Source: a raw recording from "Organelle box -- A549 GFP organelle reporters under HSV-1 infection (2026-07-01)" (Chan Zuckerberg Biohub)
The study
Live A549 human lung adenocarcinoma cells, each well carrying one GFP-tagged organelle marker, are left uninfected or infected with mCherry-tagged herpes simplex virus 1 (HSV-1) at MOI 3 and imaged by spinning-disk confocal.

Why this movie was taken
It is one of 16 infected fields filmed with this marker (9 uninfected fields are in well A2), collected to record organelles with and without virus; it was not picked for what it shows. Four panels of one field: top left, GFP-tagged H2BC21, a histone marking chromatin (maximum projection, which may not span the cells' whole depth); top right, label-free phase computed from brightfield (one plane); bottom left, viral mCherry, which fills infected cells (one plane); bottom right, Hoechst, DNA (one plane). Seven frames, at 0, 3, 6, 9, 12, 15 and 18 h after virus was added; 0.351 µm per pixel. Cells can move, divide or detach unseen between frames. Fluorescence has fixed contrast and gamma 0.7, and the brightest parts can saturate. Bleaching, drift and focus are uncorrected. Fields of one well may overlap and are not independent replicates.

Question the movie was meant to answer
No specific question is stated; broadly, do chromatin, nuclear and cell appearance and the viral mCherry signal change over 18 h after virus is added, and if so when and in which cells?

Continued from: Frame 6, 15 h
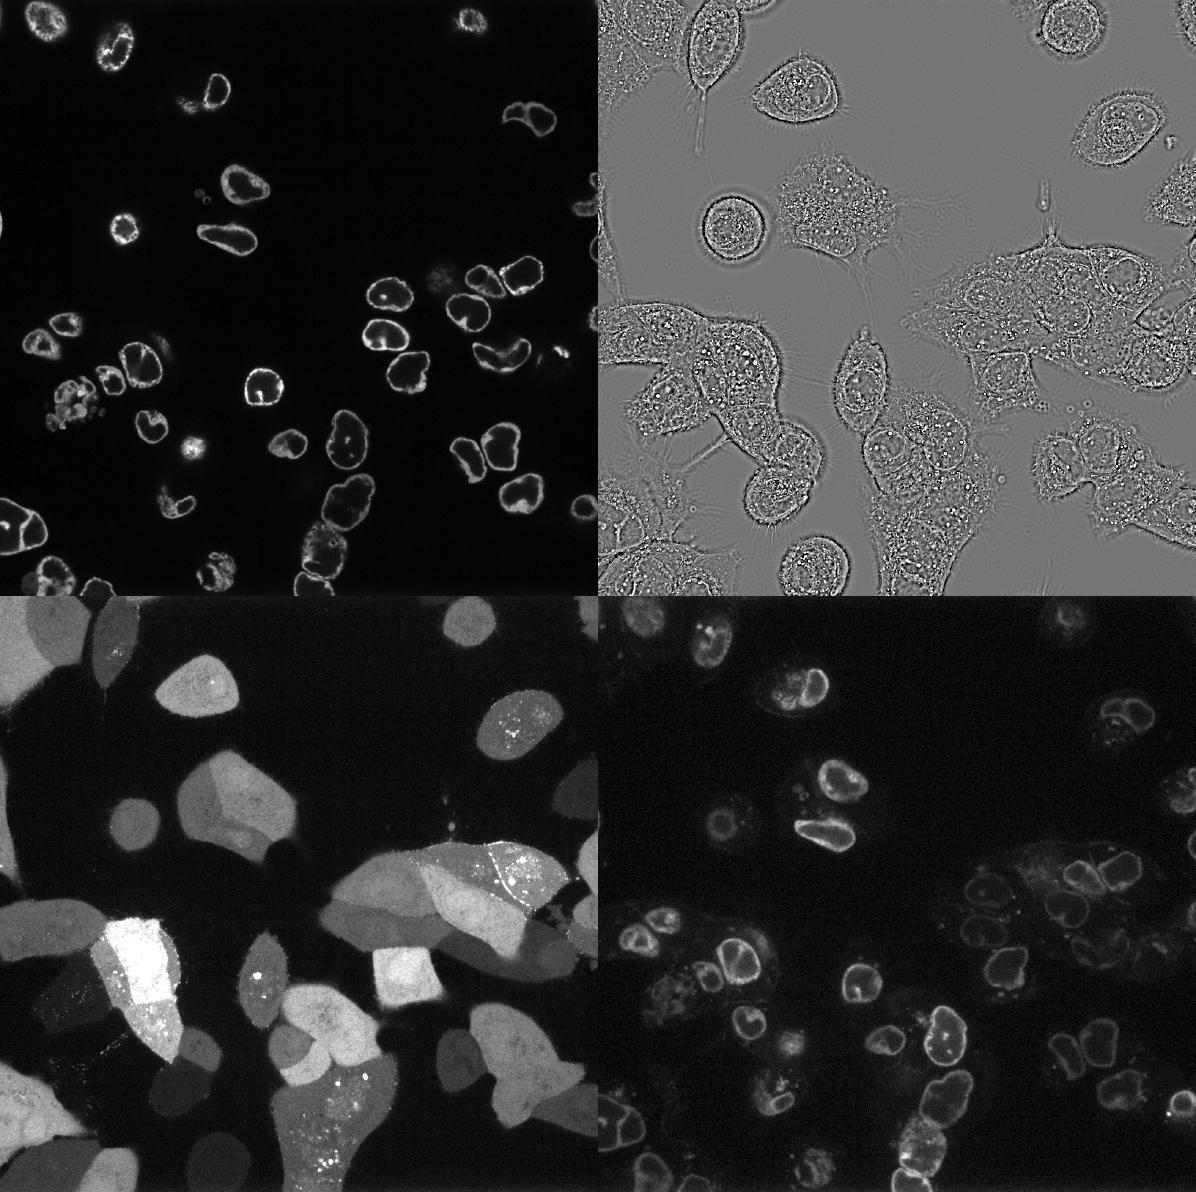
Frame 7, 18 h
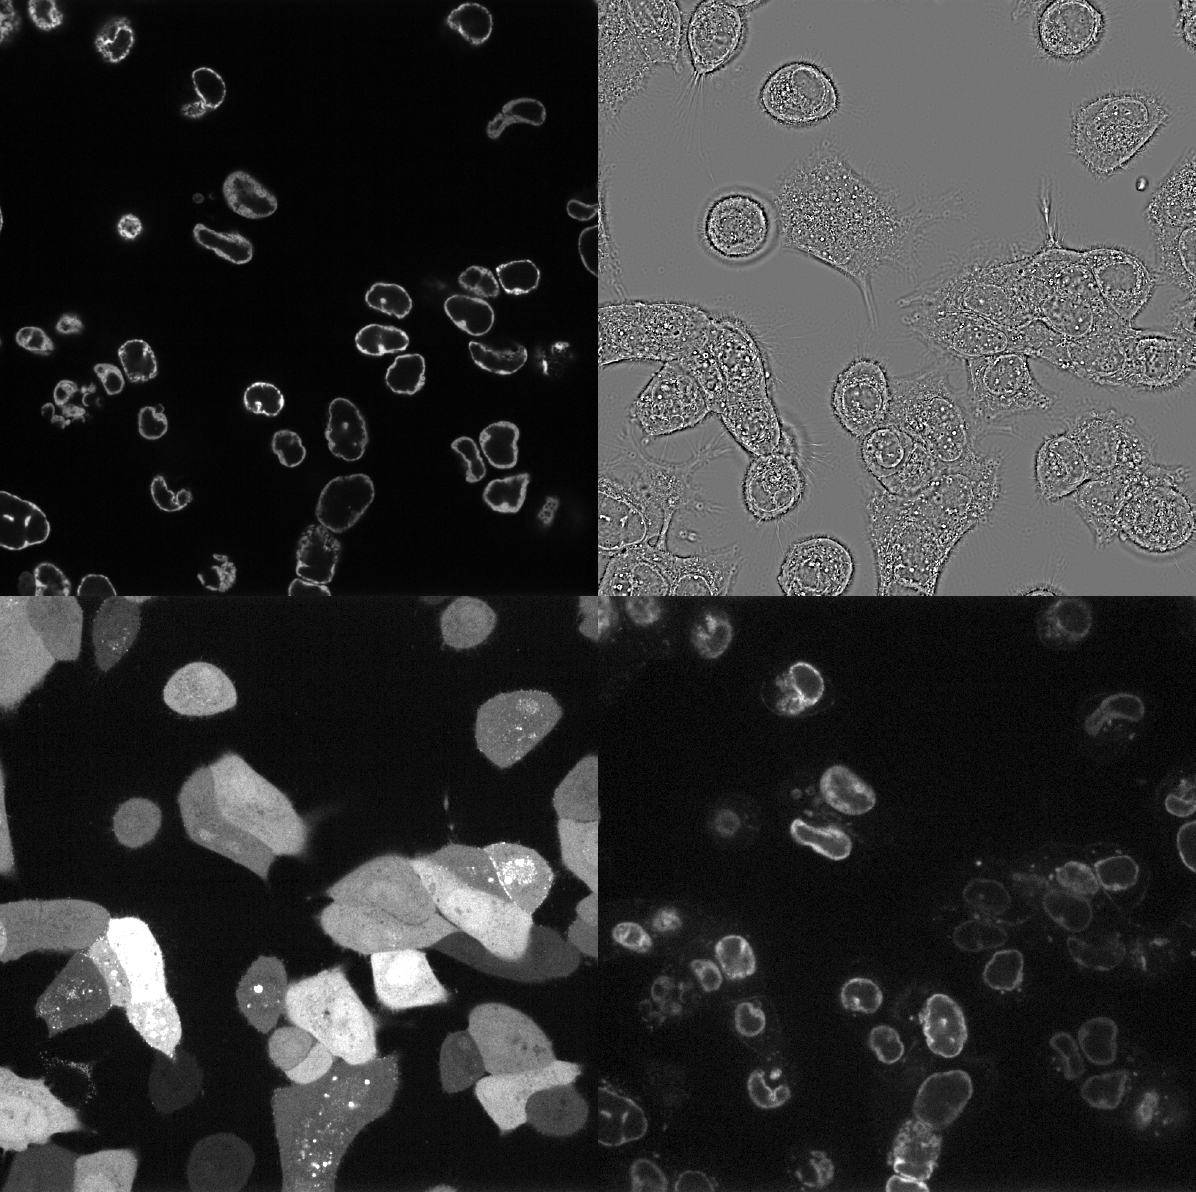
The infection is now in its late phase: late cells are filling with reporter while spent cells are lost. The lobed cell beside the left pair has filled with mCherry, so it is infected. Its earlier spots may have been incoming virus, though debris is not excluded, and its lobed chromatin is now a cluster of small hollow bodies. A lower-right cell that was weak at 12 h is now among the brightest, whereas a rounded cell below the pair is still dim despite a hollow nucleus, so reporter output remains uneven.

The shrunken cell with clumped chromatin has lost its nucleus and mCherry from view, leaving at most a small fragment in phase, most simply by death and detachment. In the left pair only the bright cell is still visible: its partner's mCherry strip and nucleus are both gone, consistent with loss of the whole cell.

The round cell at the top edge had a small rimmed nucleus; its outline has roughly doubled, from about 100 to 200 µm², and is hollow. This suggests late replication-compartment growth, although reorientation could contribute. The hollow nuclei of the right cluster look much as they did at 15 h, so their thin chromatin shells are stable over this interval.

Cells keep retracting: the tapered cell below the joined cells has lost its upper process. Most infected cells nevertheless remain attached, with mCherry retained, so wholesale lysis has not occurred by 18 h.

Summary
HSV-1 turns the host nucleus into a site for viral DNA replication, and infected cells make the mCherry reporter as viral genes are expressed. At 0 h the A549 cells were spread, with fine-textured interphase chromatin, visible nucleoli and no mCherry. By 3 h some cells had retracted, and one tapered cell showed a trace of reporter. At 6 h a first wave made mCherry, and several nuclei had chromatin confined to a rim and strands around large spaces, probably viral replication compartments. H2BC21-GFP and Hoechst agree, so DNA and histone were displaced together.

By 9 h hollow nuclei were the commonest state, and by 12 h infection was nearly field-wide. Cells progressed asynchronously, probably through differences in entry time, viral dose or cell state; in other cells onset varies by more than 3 h even in one dish (PMC5671993). mCherry kept rising to 18 h, a few rims became beaded at 12–15 h, some nuclei fragmented or disappeared, and late cells filled with reporter. Cells rounded or retracted, though some respread, and most remained attached at 18 h.

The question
The movie answers the question largely. All three features change, clearly and in most cells. mCherry is absent at 0 h, barely detectable in one cell at 3 h, clear in a first wave at 6 h, widespread at 9 h and nearly field-wide from 12 h. Chromatin moves to the nuclear rim in some cells by 6 h and in most by 9–12 h, with beading or breakup in a few from 12 h. Retraction begins by 3 h and rounding is clear at 6 h.

Three uninfected fields make no mCherry, keep textured nuclei throughout, divide, and spread to cover more of the field, while nuclear number here stays near 30. The chromatin change is therefore strongly linked to infection. Early retraction also occurs in two other infected fields and in none of the uninfected ones, so it is probably linked too, but each condition is a single well. Three-hour gaps, single-plane panels and cell movement limit timing and tracking. Hoechst also dims in uninfected cells, so it cannot be read as DNA loss.

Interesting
1. Nuclear remodelling can precede abundant reporter. At 9 h the joined cells above the sheet, and one lower-right cell, had hollow nuclei with little mCherry, and brightened later. Replication compartments may form before reporter accumulates. Confidence is moderate to high for the order; test with ICP8 labelling, frequent imaging and a polymerase inhibitor.

2. mCherry gathers in spots over some nuclei from 6 h, along some cell borders (left pair at 9 h, right cluster by 12 h) and on fine processes at the lower left at 15–18 h. HSV-1 can deliver virions directly to cell junctions (PMC8704881), so border spots could be virions, viral protein or debris. The pattern is clear, its identity uncertain; test with capsid and glycoprotein staining and electron microscopy.

3. Some hollow nuclei keep a chromatin knob inside, sometimes joined to the rim (9 h; one mid-field nucleus still at 18 h). It may be chromatin held at a surviving nucleolus, which enlarged compartments exclude in other cells (PMC6832731). Confidence is high for the knob, low for the cause; test with nucleolin and lamin labelling in three dimensions.

4. One cell probably failed mitosis. It rounded with chromatin fragments at 6 and 9 h, and a spread cell with many-lobed chromatin lay beside its empty place at 12 h and filled with mCherry by 18 h. The viral protein ICP0 can stall mitosis (PMC3447814). Confidence is moderate, since identity across the gap is inferred; test with frequent imaging and a kinetochore marker.

